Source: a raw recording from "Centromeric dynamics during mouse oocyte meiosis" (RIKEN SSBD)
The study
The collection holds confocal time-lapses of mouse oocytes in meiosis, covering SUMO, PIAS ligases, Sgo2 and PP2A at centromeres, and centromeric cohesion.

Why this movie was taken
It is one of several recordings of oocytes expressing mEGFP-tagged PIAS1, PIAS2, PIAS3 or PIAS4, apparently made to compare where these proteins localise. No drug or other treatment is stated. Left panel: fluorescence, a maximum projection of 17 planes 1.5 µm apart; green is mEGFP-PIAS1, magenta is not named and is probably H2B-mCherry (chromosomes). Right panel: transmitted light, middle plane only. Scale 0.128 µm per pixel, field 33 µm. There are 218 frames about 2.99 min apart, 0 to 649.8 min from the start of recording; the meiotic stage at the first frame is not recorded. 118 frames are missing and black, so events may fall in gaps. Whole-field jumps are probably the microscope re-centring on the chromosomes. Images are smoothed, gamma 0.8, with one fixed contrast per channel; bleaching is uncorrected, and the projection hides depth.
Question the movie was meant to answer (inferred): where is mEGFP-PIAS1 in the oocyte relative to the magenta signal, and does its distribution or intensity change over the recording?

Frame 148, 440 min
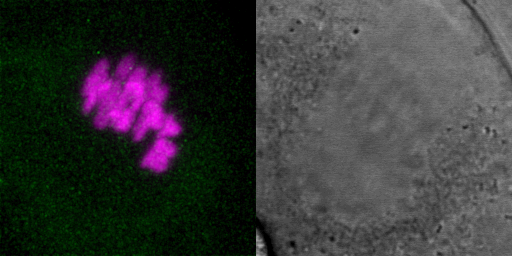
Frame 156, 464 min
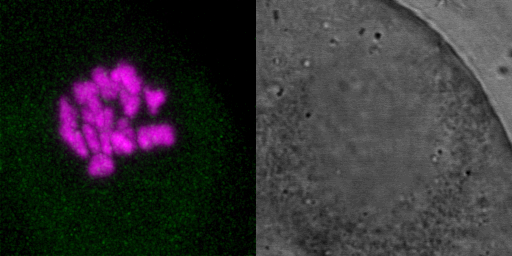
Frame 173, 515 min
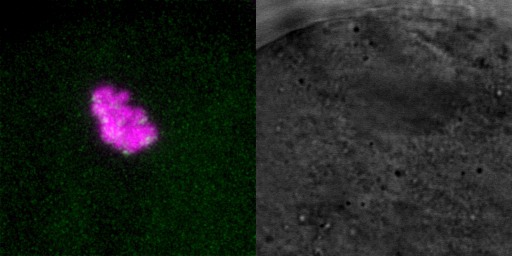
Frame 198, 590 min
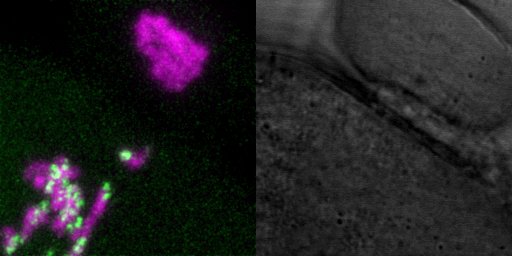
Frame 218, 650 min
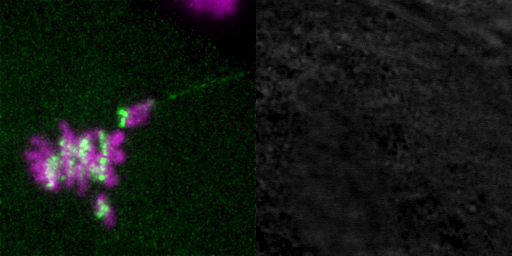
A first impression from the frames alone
PIAS1 is absent from meiosis I bivalents but forms strong, probably centromeric foci after anaphase I. Seen: no PIAS1 is detected on bivalents from 51 to 452 min, patches coat the egg's chromatin at 515 min, and bright, often paired, end-located foci last from about 575 to 650 min. Known: mouse centromeres lie near chromosome ends, and centromeric cohesion must survive anaphase I and then be made removable for meiosis II. Inference: PIAS1 binding sites are opened or created across the first division, so SUMO ligation at centromeres may differ between the two prometaphases. The slow rise in cytoplasmic signal may contribute, but cannot by itself explain such localised foci.

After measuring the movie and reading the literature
PIAS1 spots appear on chromosomes around first division
In three of three usable mouse oocytes a fluorescent SUMO enzyme, PIAS1, is undetectable on chromosomes for most of the first meiotic division and then builds up as bright spots, which in one oocyte clearly began almost two hours before the chromosomes separated rather than after.

First, what did not hold. The first reader places PIAS1 foci after anaphase I. In oocyte L2 they appear by all four onset criteria at 431-437 min on intact bivalents, while chromosomes part at about 541-548 min. In L14 three criteria give 469-475 min, before separated sets at 496 min, but the strictest gives 496 min itself. In the main oocyte onset is 460-469 min, a few minutes before visible parting. So pre-anaphase onset is clear in one of three usable oocytes and marginal in two. A fourth PIAS1 movie, L12, is too noisy to score; its signal rises only once sets are apart. The claim that foci sit at chromosome ends is visual: a measurement of distance to the chromatin edge gave no support in 13 of 13 frames, though touching chromosomes make it a weak test. PIAS1 is also still on chromatin at 51 min, and faint excess lasts a little longer.

What holds: in three of three usable oocytes mEGFP-PIAS1 is undetectable on chromosomes through most of meiosis I, within a limited sensitivity (synthetic spots of 50 grey levels recovered, of 30 often not), then forms strong foci. In the main movie chromatin rises from 1.1 to more than three times the cytoplasm. Late polar-body chromatin, bright in H2B, lacks foci in two of two movies with it in view, which excludes bleed-through. L2 has 32-41 foci, near the 40 homologous centromeres expected. Centromere identity remains an inference without a marker.

Cause is untested. Cytoplasmic fusion protein rises before foci in all three, and during their formation in L2 and L14, so expression level may help set the timing. It does not readily explain the nearly flat cytoplasm in the main movie or the empty polar-body chromosomes. Endogenous protein, dose and ligase activity cannot be examined here. PIAS2 shows foci in metaphase I and PIAS4 none, one movie each and by eye.

Maximum projection could distort position, number and attachment, and missing frames hide the steepest rise, but neither would produce the rise in three oocytes.

The file name makes this Figure 1B of the study, evidently Ding et al. 2018, which I could not open. The nearest paper opened, PMC12436617, cites it for PIAS and SUMO maintaining pericentromeric cohesin after anaphase I. I score the finding as already in the source. Possibly left over are the pre-anaphase onset and, in one oocyte, a PIAS1-positive, H2B-free thread, brighter than random lines in three of three frames and unexplained.

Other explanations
1. Rising fusion level passes a visibility or binding threshold: 35% as contributor, 10% as sole cause. For: cytoplasmic green rises before foci in all three (main about 7 to 20) and keeps rising while foci form in L2 (10 to 14.5) and L14 (23 to 32-37); onset differs by only about 40-65 min. Against: in main it is nearly flat (19 to 23) while the chromatin ratio triples, and late polar-body chromatin lacks foci. The decisive low-dose or endogenous test cannot be run here.
2. Recruitment only after anaphase I (first reader): 10%. For: most of the intensity comes afterwards; L12 rise and the strictest L14 criterion fall after separation. Against: L2, clearly.
3. Bleed-through: below 2% for PIAS1 (polar-body chromatin). It may explain the PIAS4 chromatin signal (green-magenta correlation about 0.4-0.6).
4. Depth, focus or compaction: 5-10% as cause of the rise, more for its size; main and L14 have moves or gaps at this stage. Against: L2 rises on a face-on plate of about 140-150 square microns.
5. Fusion-protein aggregates on chromosomes: 5%. Count near 40 in L2 argues against, the failed edge test slightly for.

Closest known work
Nearest opened: PMC12436617 (passages). Same: PIAS/SUMO acting at the pericentromere after anaphase I, citing Ding 2018. Different: no PIAS imaging in passages read. Left as possibly new: pre-anaphase onset in one clear oocyte, and a one-oocyte thread.
Ding et al. 2018 Curr Biol (no PMC id found, not opened): same data set, judged from title and citations.
PMC11496499 (passages): SUMO-2/3 on oocyte chromatin after GVBD, with Aurora-B at pre-MI, MI and MII; SUMO, not PIAS1.
PMC9194678 (passages): SUMO at pericentromeric heterochromatin before division; not PIAS1.
PMC8013787 (passages): cohesin deprotection in meiosis II; no PIAS in the passages returned.
PMC5222697 (abstract only): worm PIAS homologue GEI-17 and ring complexes between homologues.
PMC10497417, PMC3338505 (abstracts only): somatic SUMO/catenane and ultrafine-bridge work, leads for the thread.

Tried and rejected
Edge-location test: ran, gave no support (13 of 13 frames not significant in the expected direction). 
Spot metric on other ligases: not specific. It gives PIAS4 an excess of 2.6 and PIAS2 3.1 per 1000 px at baseline, although PIAS4 shows no foci by eye, and finds no consistent PIAS2 onset; the PIAS2/PIAS4 statements are therefore visual. 
L12: density is nearly as high off chromatin as on it (2.5 against 3.6), not scored. 
'Onset follows a clock': narrowed, since n=3 and L14 onset moves by up to 27 min with the criterion. 
Artefacts: each plane stack is maximum-projected, which hides depth, can merge sister foci, and cannot show a spot is on rather than above a chromosome; it could affect counts, location and the thread's apparent attachment, but not create the rise in all three movies. Contrast, gamma 0.8 and clipping at 255 are per movie, so absolute levels and fold changes are not compared across movies, and late ratios are display values. Missing frames (13 in main at anaphase, 6 in L14) hide the steepest part. PIAS3 not opened.

